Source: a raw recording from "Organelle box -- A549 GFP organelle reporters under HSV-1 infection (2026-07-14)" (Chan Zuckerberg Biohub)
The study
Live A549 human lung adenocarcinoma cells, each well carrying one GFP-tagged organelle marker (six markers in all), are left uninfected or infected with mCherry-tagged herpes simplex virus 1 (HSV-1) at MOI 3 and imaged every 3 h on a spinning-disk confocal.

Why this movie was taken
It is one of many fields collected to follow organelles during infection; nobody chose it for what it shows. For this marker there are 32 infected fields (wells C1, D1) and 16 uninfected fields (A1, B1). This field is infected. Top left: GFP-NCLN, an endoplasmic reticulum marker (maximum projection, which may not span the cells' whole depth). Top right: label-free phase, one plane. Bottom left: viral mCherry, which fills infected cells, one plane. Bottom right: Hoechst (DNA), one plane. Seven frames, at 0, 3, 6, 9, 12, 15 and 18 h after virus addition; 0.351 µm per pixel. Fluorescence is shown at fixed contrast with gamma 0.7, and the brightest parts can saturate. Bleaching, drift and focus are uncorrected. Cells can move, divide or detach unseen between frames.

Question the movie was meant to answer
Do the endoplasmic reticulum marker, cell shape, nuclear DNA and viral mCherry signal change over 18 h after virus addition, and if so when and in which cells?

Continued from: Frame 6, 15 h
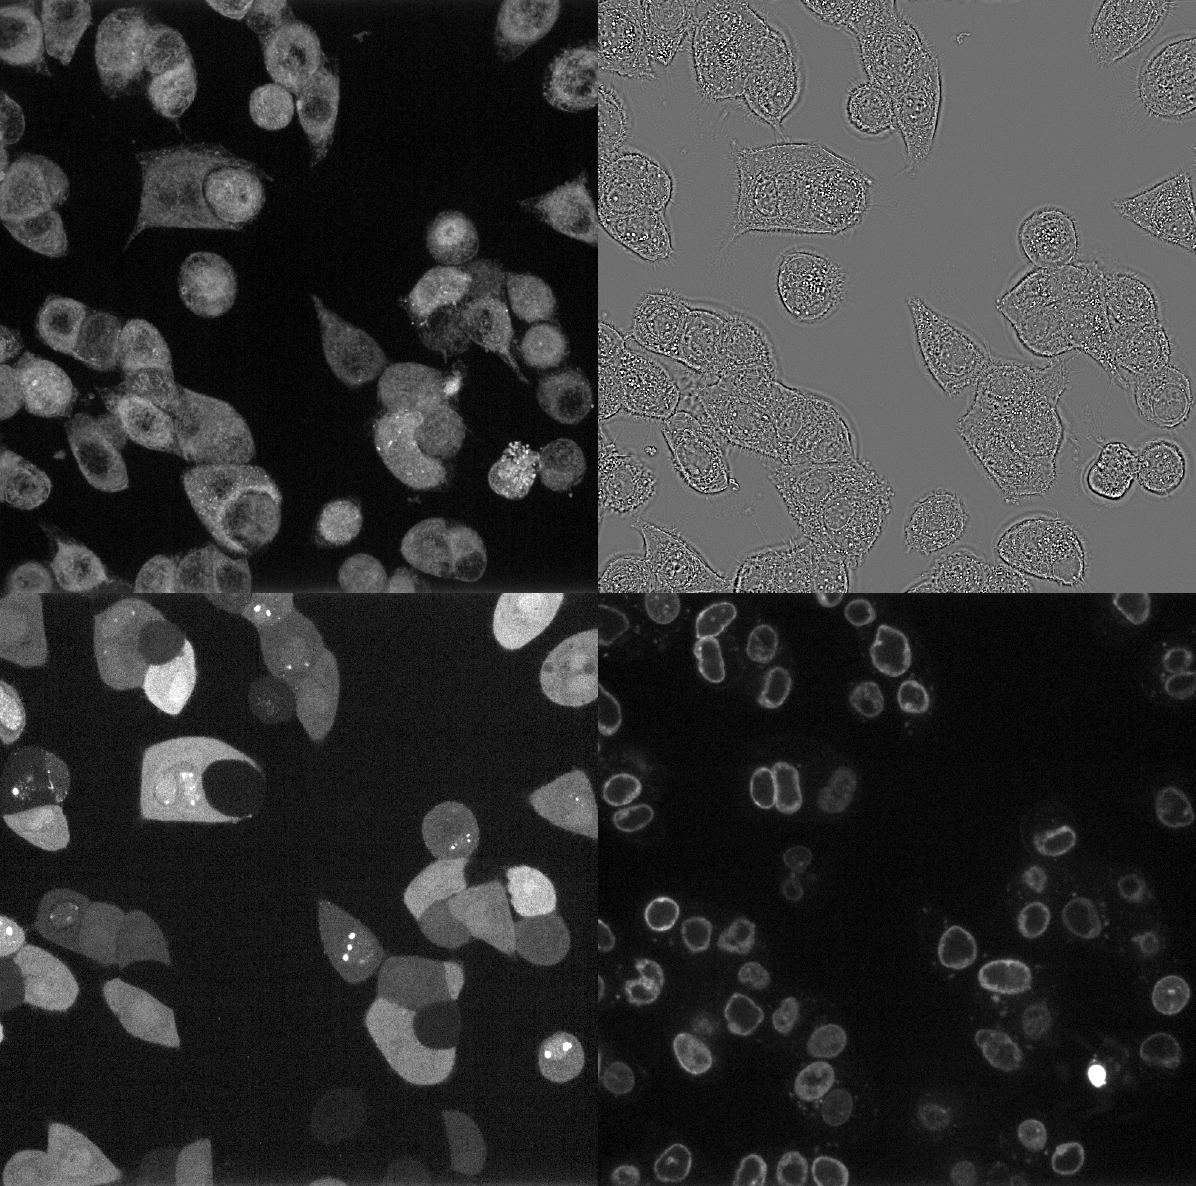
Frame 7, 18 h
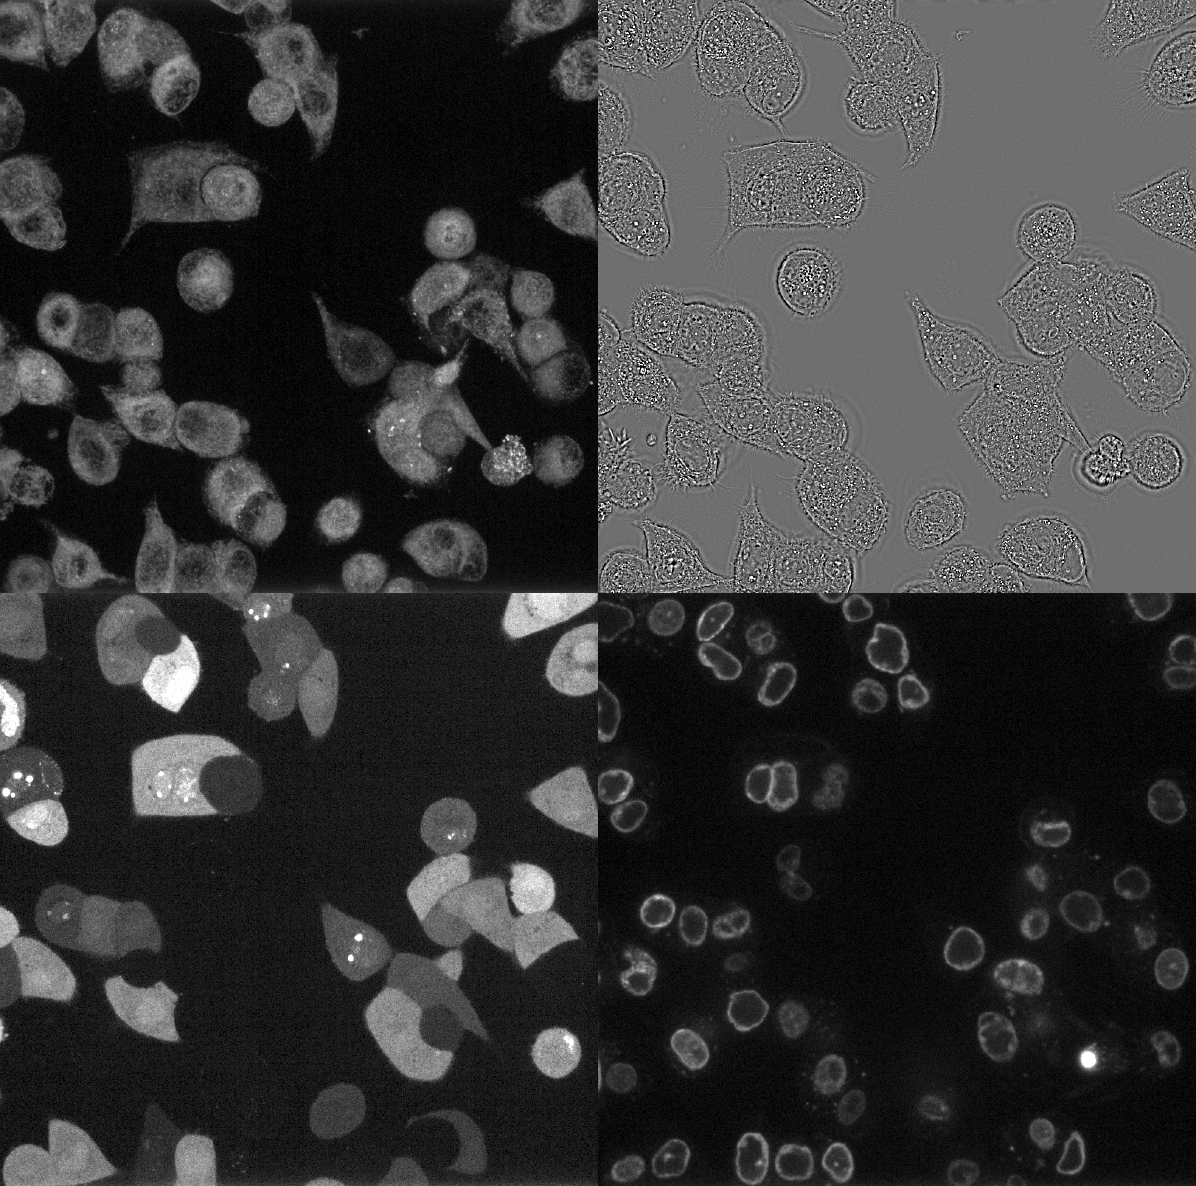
Viral expression is still rising in late starters. The neighbour wrapped by the large spread cell, faint at 15 h, has roughly tripled its signal above background, and its DNA is lobed and uneven rather than clearly hollowed. Its resistance was a delay, from late expression of the original virus or spread from the positive cell. The isolated round cell with the lobed nucleus and the cradled pair remain negative.

Tagged product is still reorganising. Spots over the large cell's two nuclei have become more numerous, while the teardrop cell has fewer, now two large ones, consistent with coalescence. The round cell beside the apoptotic one went from two large spots to one as its diffuse signal rose, so the assemblies may disperse or merge, though one plane could miss them.

Infected cells still move: a moderately positive cell in the central cluster has extended a taper to the apoptotic cell. GFP-NCLN remains patchy, with dark gaps in the cytoplasm of cells at the field's edge, suggesting local ER displacement; the large dark oval in one of the brightest mCherry cells coincides with its nucleus. ER elsewhere stays distributed, and widespread lysis is not evident by 18 h.

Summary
HSV-1 replicates in the host nucleus, so productive infection is expected to displace chromatin, make viral protein throughout the cell and load the ER with viral glycoproteins. At 0 h these A549 cells formed flat islands, with NCLN-marked ER filling the cytoplasm around textured nuclei. By 3 h many cells had retracted, before any detectable mCherry; ER-covered area fell from 63% of the field to 35% by 18 h, while it rose in two uninfected fields. At 6 h weak reporter appeared in a minority, with puncta in two cells, and some nuclei developed Hoechst-dark interiors with DNA at the rim, consistent with replication compartments. Reporter filled about half the cells at 9 h, most by 12 h and about three-quarters by 15–18 h, brightening as hollowing spread. mCherry puncta later became fewer or more numerous, depending on the cell. Rounding was partly reversible: some infected cells stretched out again. The ER mostly followed cell shape, becoming patchy in a few cells from 12–15 h. One intact cell became apoptotic, but widespread lysis was not evident. No mitotic figure was seen here after 0 h, whereas both uninfected fields had some.

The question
Largely answered. Viral mCherry clearly rises from 6 h onward, unevenly between cells, and stays at background in uninfected fields. Nuclear DNA clearly moves to the rim from 6–9 h, mainly in positive cells and occasionally before visible reporter (9 h: most positive nuclei, about a quarter of negative ones; uncommon in uninfected fields); the lobed-nucleus cell and the cradled pair stay negative to 18 h without clear hollowing. Cell shape changes from 3 h, in positive and negative cells alike; two other infected fields also retract and the two uninfected ones do not, so it goes with virus exposure, though the cause in each cell is unreported. GFP-NCLN redistributes with shape; patchiness in a few cells from 12–15 h is a candidate infection-related change. Mean GFP-NCLN in ER-covered area falls by about 42% here and 20–28% in uninfected fields, so bleaching may explain part; reduced host expression is possible, but rounding alters what the projection captures.

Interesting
1. Cells repeatedly wrap round neighbours, as in the large spread cell (9–18 h) and the mCherry-negative cradled pair (apposed from 3 h, clearly cupped by 12 h). This could be overlap or cell-in-cell invasion. Similar wrapping occurs in another infected field, and uninfected cells also overlap. The wrapping is clear, but enclosure is uncertain. Membrane dye with z-stacks across infected and uninfected fields would test it.

2. Large mCherry puncta often occur in cells with weak diffuse signal; the round cell beside the apoptotic one went from two spots to one as its diffuse signal rose (15–18 h). Puncta might mark a stalled or earlier stage, although the large spread cell has both. Confidence is moderate to low. Faster z-stack tracking, then ICP8 and capsid staining, would test this.

3. The large cell's two nuclei seem to hollow out of step: one looks hollow at 6 h, its partner only by 9 h. Genome delivery may differ between nuclei sharing a cytoplasm. Confidence is low, given single-plane imaging and only one nucleus visible there at 3 h, so the second may have been out of plane or joined by fusion. Viral genome FISH with membrane labelling would test it.

